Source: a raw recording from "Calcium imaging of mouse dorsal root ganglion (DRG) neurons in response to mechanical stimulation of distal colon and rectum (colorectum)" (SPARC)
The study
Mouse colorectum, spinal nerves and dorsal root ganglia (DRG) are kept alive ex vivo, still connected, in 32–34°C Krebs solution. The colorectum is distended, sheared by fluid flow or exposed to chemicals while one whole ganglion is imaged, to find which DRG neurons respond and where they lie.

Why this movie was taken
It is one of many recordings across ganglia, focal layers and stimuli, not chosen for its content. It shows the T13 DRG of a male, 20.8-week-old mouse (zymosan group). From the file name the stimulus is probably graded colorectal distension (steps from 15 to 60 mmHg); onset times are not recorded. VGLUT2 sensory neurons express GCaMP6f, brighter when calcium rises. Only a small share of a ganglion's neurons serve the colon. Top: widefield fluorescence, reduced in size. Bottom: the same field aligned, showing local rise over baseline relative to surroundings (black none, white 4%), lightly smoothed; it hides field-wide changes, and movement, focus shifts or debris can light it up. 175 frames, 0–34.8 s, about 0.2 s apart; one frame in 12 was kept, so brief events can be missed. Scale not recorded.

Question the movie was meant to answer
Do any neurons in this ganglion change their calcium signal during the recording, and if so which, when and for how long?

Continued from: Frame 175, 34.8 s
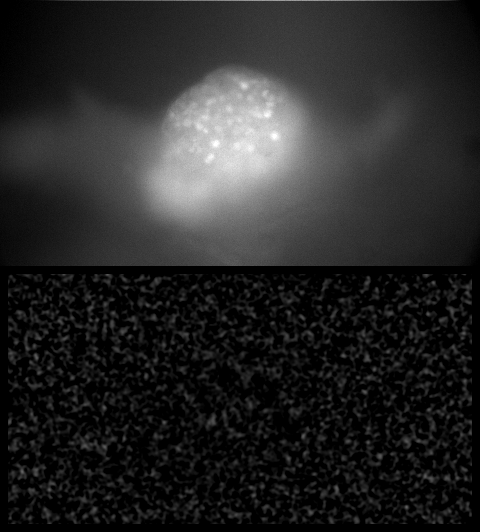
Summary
Stretch-sensitive endings in the colorectal wall send spikes along spinal afferents. When these invade a DRG soma, calcium enters through voltage-gated channels and GCaMP6f brightens; pumps, exchangers and mitochondria then restore baseline. Here most somata kept a constant brightness, and three sites carried the strong activity. The compact neuron was raised at 0 s, fell to a trough at 8–9.6 s, refilled to a peak near 16 s, fell with a partial rebound at 21.6 s, and fired one more bout peaking at 25.6 s. All episodes lie on the same soma. A second neuron rose over the first second, held its calcium to about 18 s, kept part of it to about 25 s and then released it by about 28 s. The elongated site faded slowly through the whole recording. The map's zero sits above the true resting level of these three cells, so a cell that vanishes from it has not necessarily stopped. Two weaker somata were also active: one on the opposite flank in short repeated rises, and one in the lower soma-bearing region at 8.3–11 s and from 23.2 s to the end.

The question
Yes. The compact neuron was clearly raised from 0 to about 7 s, from 9.8 to about 23 s and from 24.4 to 27 s, and was fully low only after about 29 s. The second neuron was raised from before filming, rose further at 0–1 s, stepped down at 18–20 s and reached its lowest level after 28 s. The elongated site declined by about 6% of its brightness with no clear end. Over the same time resting somata changed by less than about 1%, so bleaching, focus and movement are poor explanations. The flank soma peaked near 9.8, 12.2, 14.4, 21–23, 27 and 32.6 s. These weak signals are less certain, but somata at the same places are active in another recording of this ganglion. The three strong sites and the flank soma also change during a shear recording of the same layer, so their activity is not specific to distension. They could be spontaneously active or respond to both stimuli; without stimulus times the cause cannot be named.

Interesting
1. The compact neuron fires in separate bouts without always emptying its calcium between them. This could be intrinsic bursting, repeated gut contractions or pressure steps. The ganglion shifted slightly at about 24.8 s and back at about 29.6 s, close to the 5-s pressure steps used in earlier work (PMC6513768), but the last bout began before the first shift, so the link is only a guess. Full-rate imaging with pressure recording, then blocking the peripheral nerve, would separate gut-driven from ganglion-generated bouts.

2. The second neuron held its plateau for about 17 s, whereas the brief bout elsewhere halved in about a second. This suggests sustained, slowly adapting firing, and its partial load from 20 to 25 s suggests slower firing rather than silence, with moderate confidence because cells may clear calcium differently. Nerve block reveals the true calcium baseline of spontaneously active DRG neurons in other work (PMC11017743) and would test this here.

3. The elongated site sits beside the compact neuron, yet it faded evenly while its neighbour fell, refilled and fell again. Strong coupling through satellite glia therefore looks unlikely, in keeping with dye coupling being absent in 3-month-old mice and seen in only 3–23% of neurons at 8–24 months (PMC9916822), though weak coupling remains possible and inflammation might change it. Such a slow, smooth fade is hard to read as spikes; recording the soma electrically during imaging would show whether it was firing at all.

